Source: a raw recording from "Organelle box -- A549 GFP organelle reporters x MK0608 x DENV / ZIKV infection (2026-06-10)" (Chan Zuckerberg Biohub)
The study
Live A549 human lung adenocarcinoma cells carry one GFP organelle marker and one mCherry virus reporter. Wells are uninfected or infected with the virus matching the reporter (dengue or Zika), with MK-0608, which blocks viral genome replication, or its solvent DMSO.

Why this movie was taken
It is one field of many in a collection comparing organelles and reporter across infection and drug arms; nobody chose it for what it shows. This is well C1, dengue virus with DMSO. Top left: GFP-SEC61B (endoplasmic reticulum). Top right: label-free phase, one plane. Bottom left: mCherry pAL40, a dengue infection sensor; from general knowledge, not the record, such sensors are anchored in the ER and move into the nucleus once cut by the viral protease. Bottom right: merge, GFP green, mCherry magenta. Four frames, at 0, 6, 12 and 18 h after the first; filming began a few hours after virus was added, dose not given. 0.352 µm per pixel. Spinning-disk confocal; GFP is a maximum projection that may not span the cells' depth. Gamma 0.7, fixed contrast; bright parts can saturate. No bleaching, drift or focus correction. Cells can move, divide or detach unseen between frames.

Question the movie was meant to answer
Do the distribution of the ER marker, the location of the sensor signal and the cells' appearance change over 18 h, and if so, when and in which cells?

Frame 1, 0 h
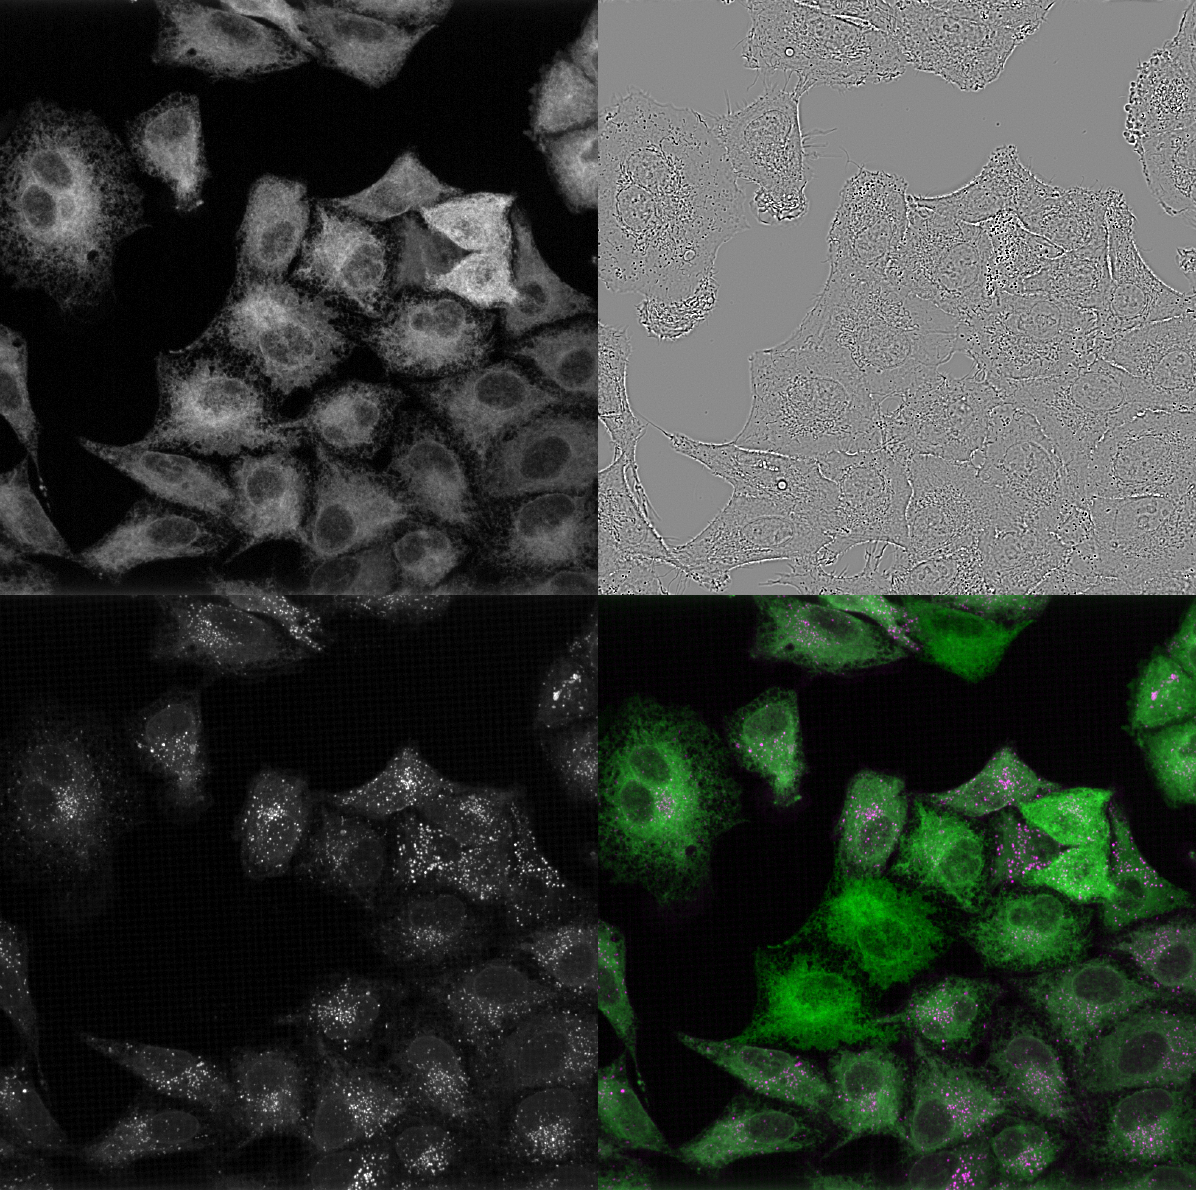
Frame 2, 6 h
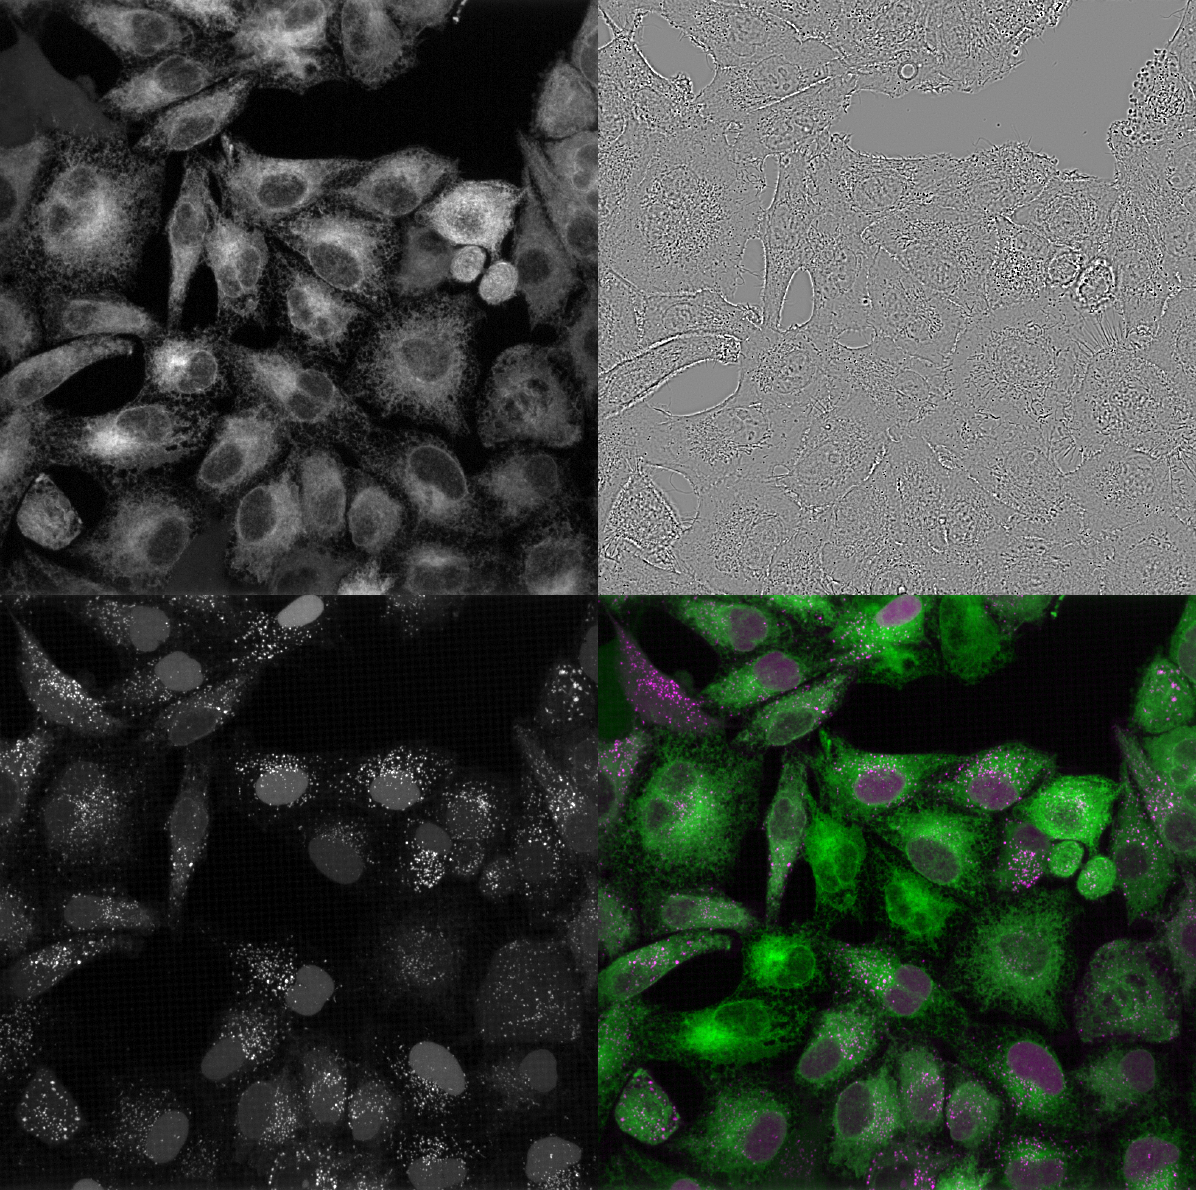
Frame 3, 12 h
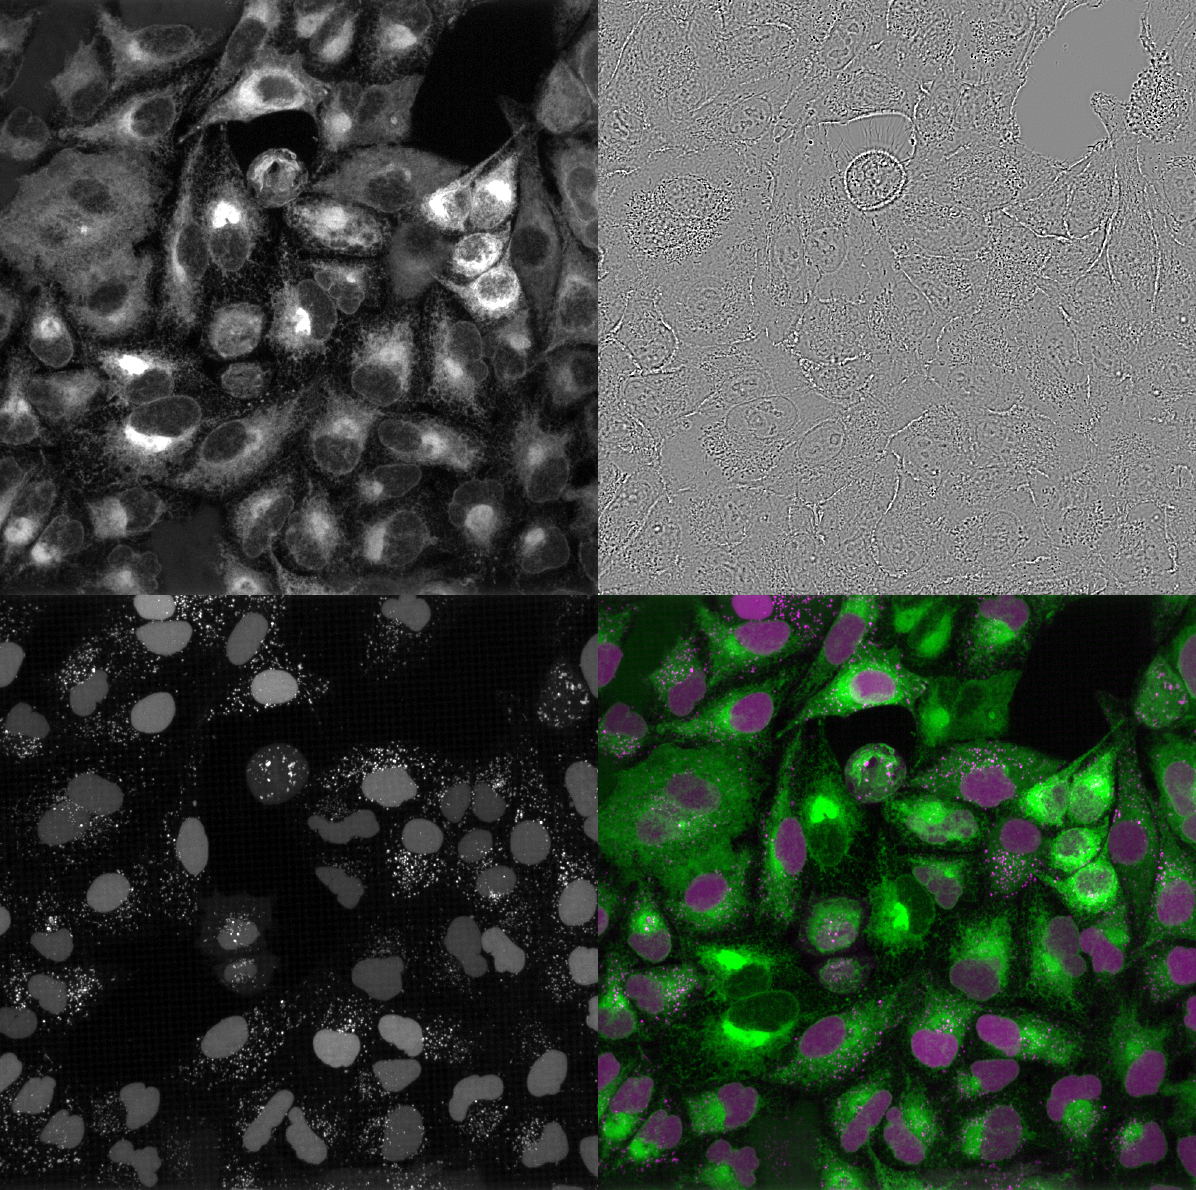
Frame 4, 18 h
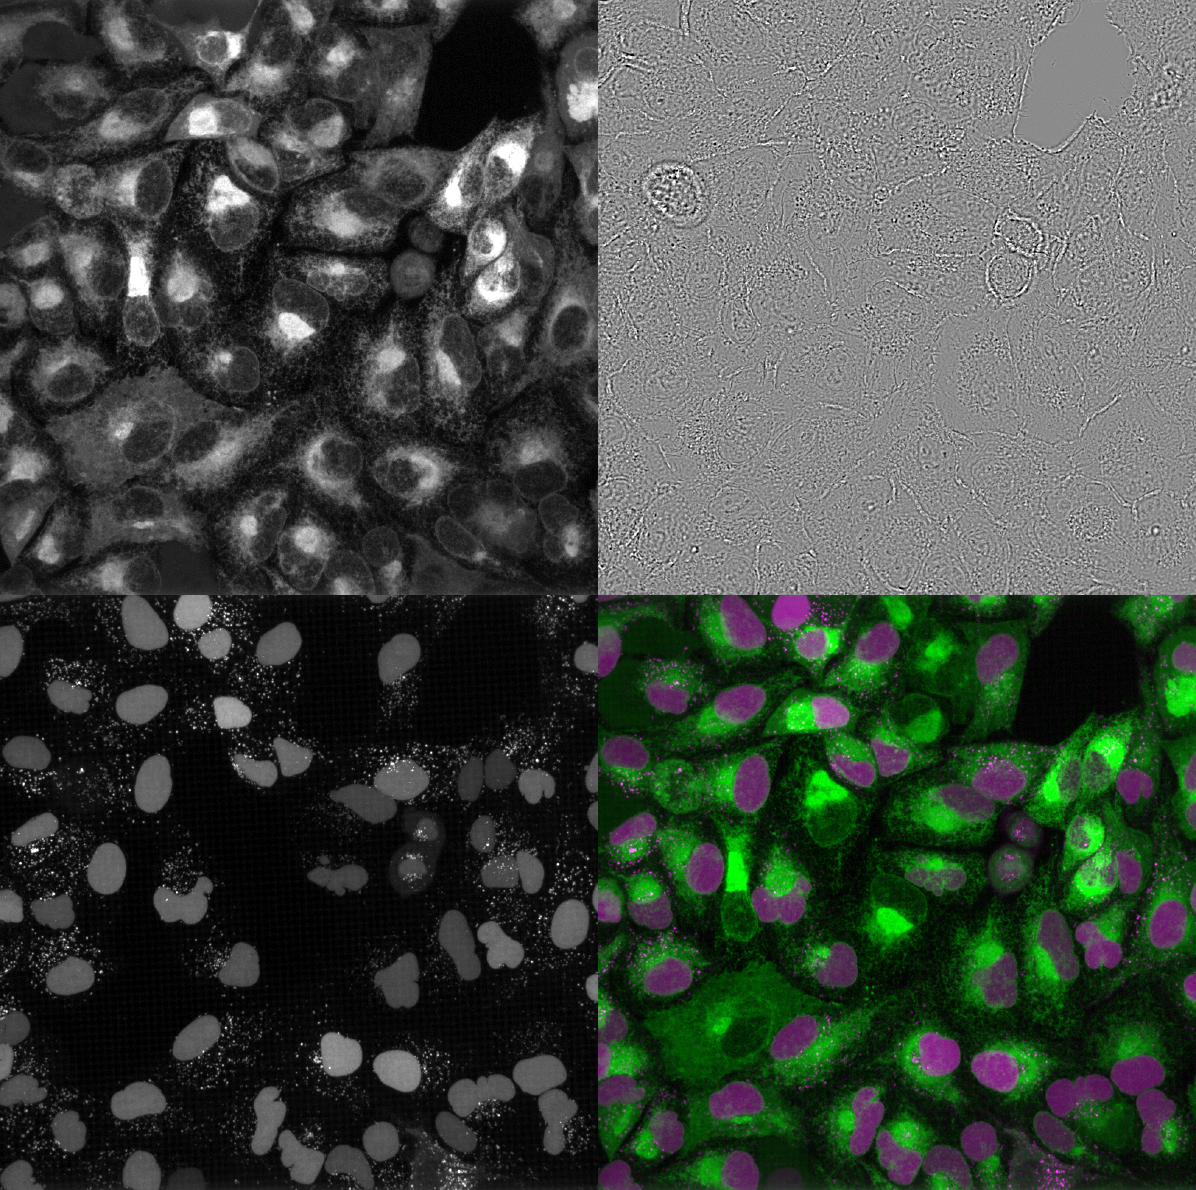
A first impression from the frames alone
Cells with almost no protease sensor gather their ER first and among the most tightly. Two adjoining sensor-poor cells already hold a dense juxtanuclear SEC61B patch at 6 h, when nearly all sensor-bearing cells, including those with filled nuclei, are still reticular. At 12 and 18 h sensor-poor cells carry some of the brightest and sharpest masses, visible in the SEC61B panel alone. Infection is the likely cause of the masses, but it does not explain why the cells lacking the reporter lead. One guess is that an abundant ER-anchored substrate occupies NS2B-NS3, or alters the ER membrane, and so slows polyprotein processing and remodelling. Others are earlier or heavier infection of a related pair, higher SEC61B expression, or a sensor-silenced subclone with different ER physiology. If the reporter does delay infection, sensor timing would be biased in every well. The sample is a handful of cells.

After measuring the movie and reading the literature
Early ER clumping does not track missing sensor
In one field, two of four neighbouring cells lacking the red dengue sensor gather their endoplasmic reticulum early, but the four sensor-free cells measured outside that group do not lead and many sensor-bearing cells clump just as early, so these movies do not support the missing sensor as the cause.

What speaks for the claim, first. At 6 h, 2 of 8 sensor-free cells in four infected fields have a strong ER patch, against 12 to 15 of 117 sensor-bearing cells; the lean is towards the claim but not significant (p=0.30). The most condensed of all 125 cells is sensor-free. Viral protein or RNA in those cells cannot be read, and matched lines with and without sensor were not filmed, so cause is untested.

What is seen. In the main field two adjoining sensor-free cells have ordinary, reticular ER at 0 h. At 6 h four stand there, probably daughters, and 2 of 4 carry a dense patch, ranks 1 and 4-5 of 30; the others are still reticular. At 12 h the four hold the first, second, fifth and sixth brightest masses of 52. Relative to their own ER they are mid-ranking, but saturation lowers that index, so sharpness is unresolved. At 18 h three rank 6, 7 and 9 of 58 and one 52.

The lead is confined to that group. Without it, the other four sensor-free cells at 6 h are indistinguishable from sensor-bearing cells (p=0.95). Two in C_1_2 remain among the lower-ranked cells through 18 h and those of C_1_13 are mixed. Fourteen of the 16 most condensed cells carry sensor, so lacking it is not needed. Nor is it sufficient without active infection: no sensor-free cell is condensed at 6 h in the uninfected (0 of 6) or MK-0608 (0 of 3) field, and they look diffuse later.

A graded slope at 6 h (rho -0.37) seemed to favour the claim. A similar one is there at 0 h (-0.33) and under MK-0608 (-0.31), and a weaker, non-significant one without virus (-0.21). The 6 h slope is not detectably steeper, though the controls are small. Cell height and the projection may produce it; that is inference. By 12-18 h the relation with nuclear sensor is inconsistent.

The most likely reading is one related or neighbouring group infected or responding early, effectively one or two events. This is not shown, only more economical than sensor burden.

The record says nothing about it and has no paper. The nearest opened paper, PMC9640912, reports dengue-driven perinuclear ER increase beside a protease reporter; PMC10754076 shows the ER concentrating live. Whether a reporter shifts this timing is the only unreported part I found, and these movies do not establish it.

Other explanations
1. Sensor delays processing or remodelling: about 8%. For: index falls with sensor at 6 h, rho -0.37, n=125, p=2e-5, unchanged when GFP level and area are controlled (-0.38), and the overall lean above. Against: the slope at 0 h, before masses, is -0.33 (n=107); MK-0608 -0.31 (n=35, p=0.07; -0.45, p=0.01 without sensor-free cells); uninfected -0.21 (n=42, p=0.18). The 6 h slope does not differ from these (p=0.74, 0.74, 0.35), although small controls give little power. The 0 h cells were already infected for a few hours, so only the uninfected field is truly virus-free and its slope alone is not significant. At 12-18 h the relation to nuclear sensor is inconsistent (-0.25 to 0.30).
2. Earlier or heavier infection of related cells: about 50%, one form of the best explanation; untestable here.
3. More SEC61B makes masses look brighter: partial cause, about 40%. Against: SEC61B ranks 5-20 of 30 at 6 h.
4. Sensor-silenced subclone with different ER physiology: about 10%. Against: ordinary index at 0 h, none condensed in the two control fields at 6 h.
5. Imaging: projection and cell height can produce the baseline slope and change apparent brightness, and saturation clips 12 h masses. Under 5% as the whole cause of the 6 h patches, since the same frame shows reticular neighbours and patches then are hardly saturated (0.0014% of the GFP panel).

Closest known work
PMC9640912 (opened, passages): nearest. Dual reporter in live dengue-infected cells; text and the Figure 8 caption report perinuclear ER signal rising over 20-24 h (n=14 infected, 12 mock) and correlating positively with nuclear reporter. Same: single-cell ER gathering beside a protease reporter. Differs: passages read do not compare cells with and without the reporter.
PMC10754076 (opened, passages): Zika, and similarly dengue, concentrate ER into perinuclear main replication compartments from about 16 h. Same: the mass. Differs: no sensor-level question.
PMC3366941, PMC5826272, PMC12336820 (not opened; abstracts): early dengue ER rearrangement; cell-to-cell variation in viral RNA; location dependence of protease reporter cutting.
What is left as new: only whether sensor level shifts ER timing, which is not shown here.

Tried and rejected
Automatic nucleus detection at 6 h (over 120 points per field), replaced by hand placement, which is not blinded. The 6 h negative correlation as support for sensor burden, after the same test at 0 h and in control fields. A cross-correlation check for overlap of C1 fields gave 0.023-0.028 throughout, but its positive control crashed, so it does not count. Some border cells, such as (435,572), may have inflated indices. Single-cell tracking from 0 h was not attempted across 6 h gaps. Sensor-free threshold (total below 4) misses cells contaminated by neighbours' puncta, for example two in the uninfected field.

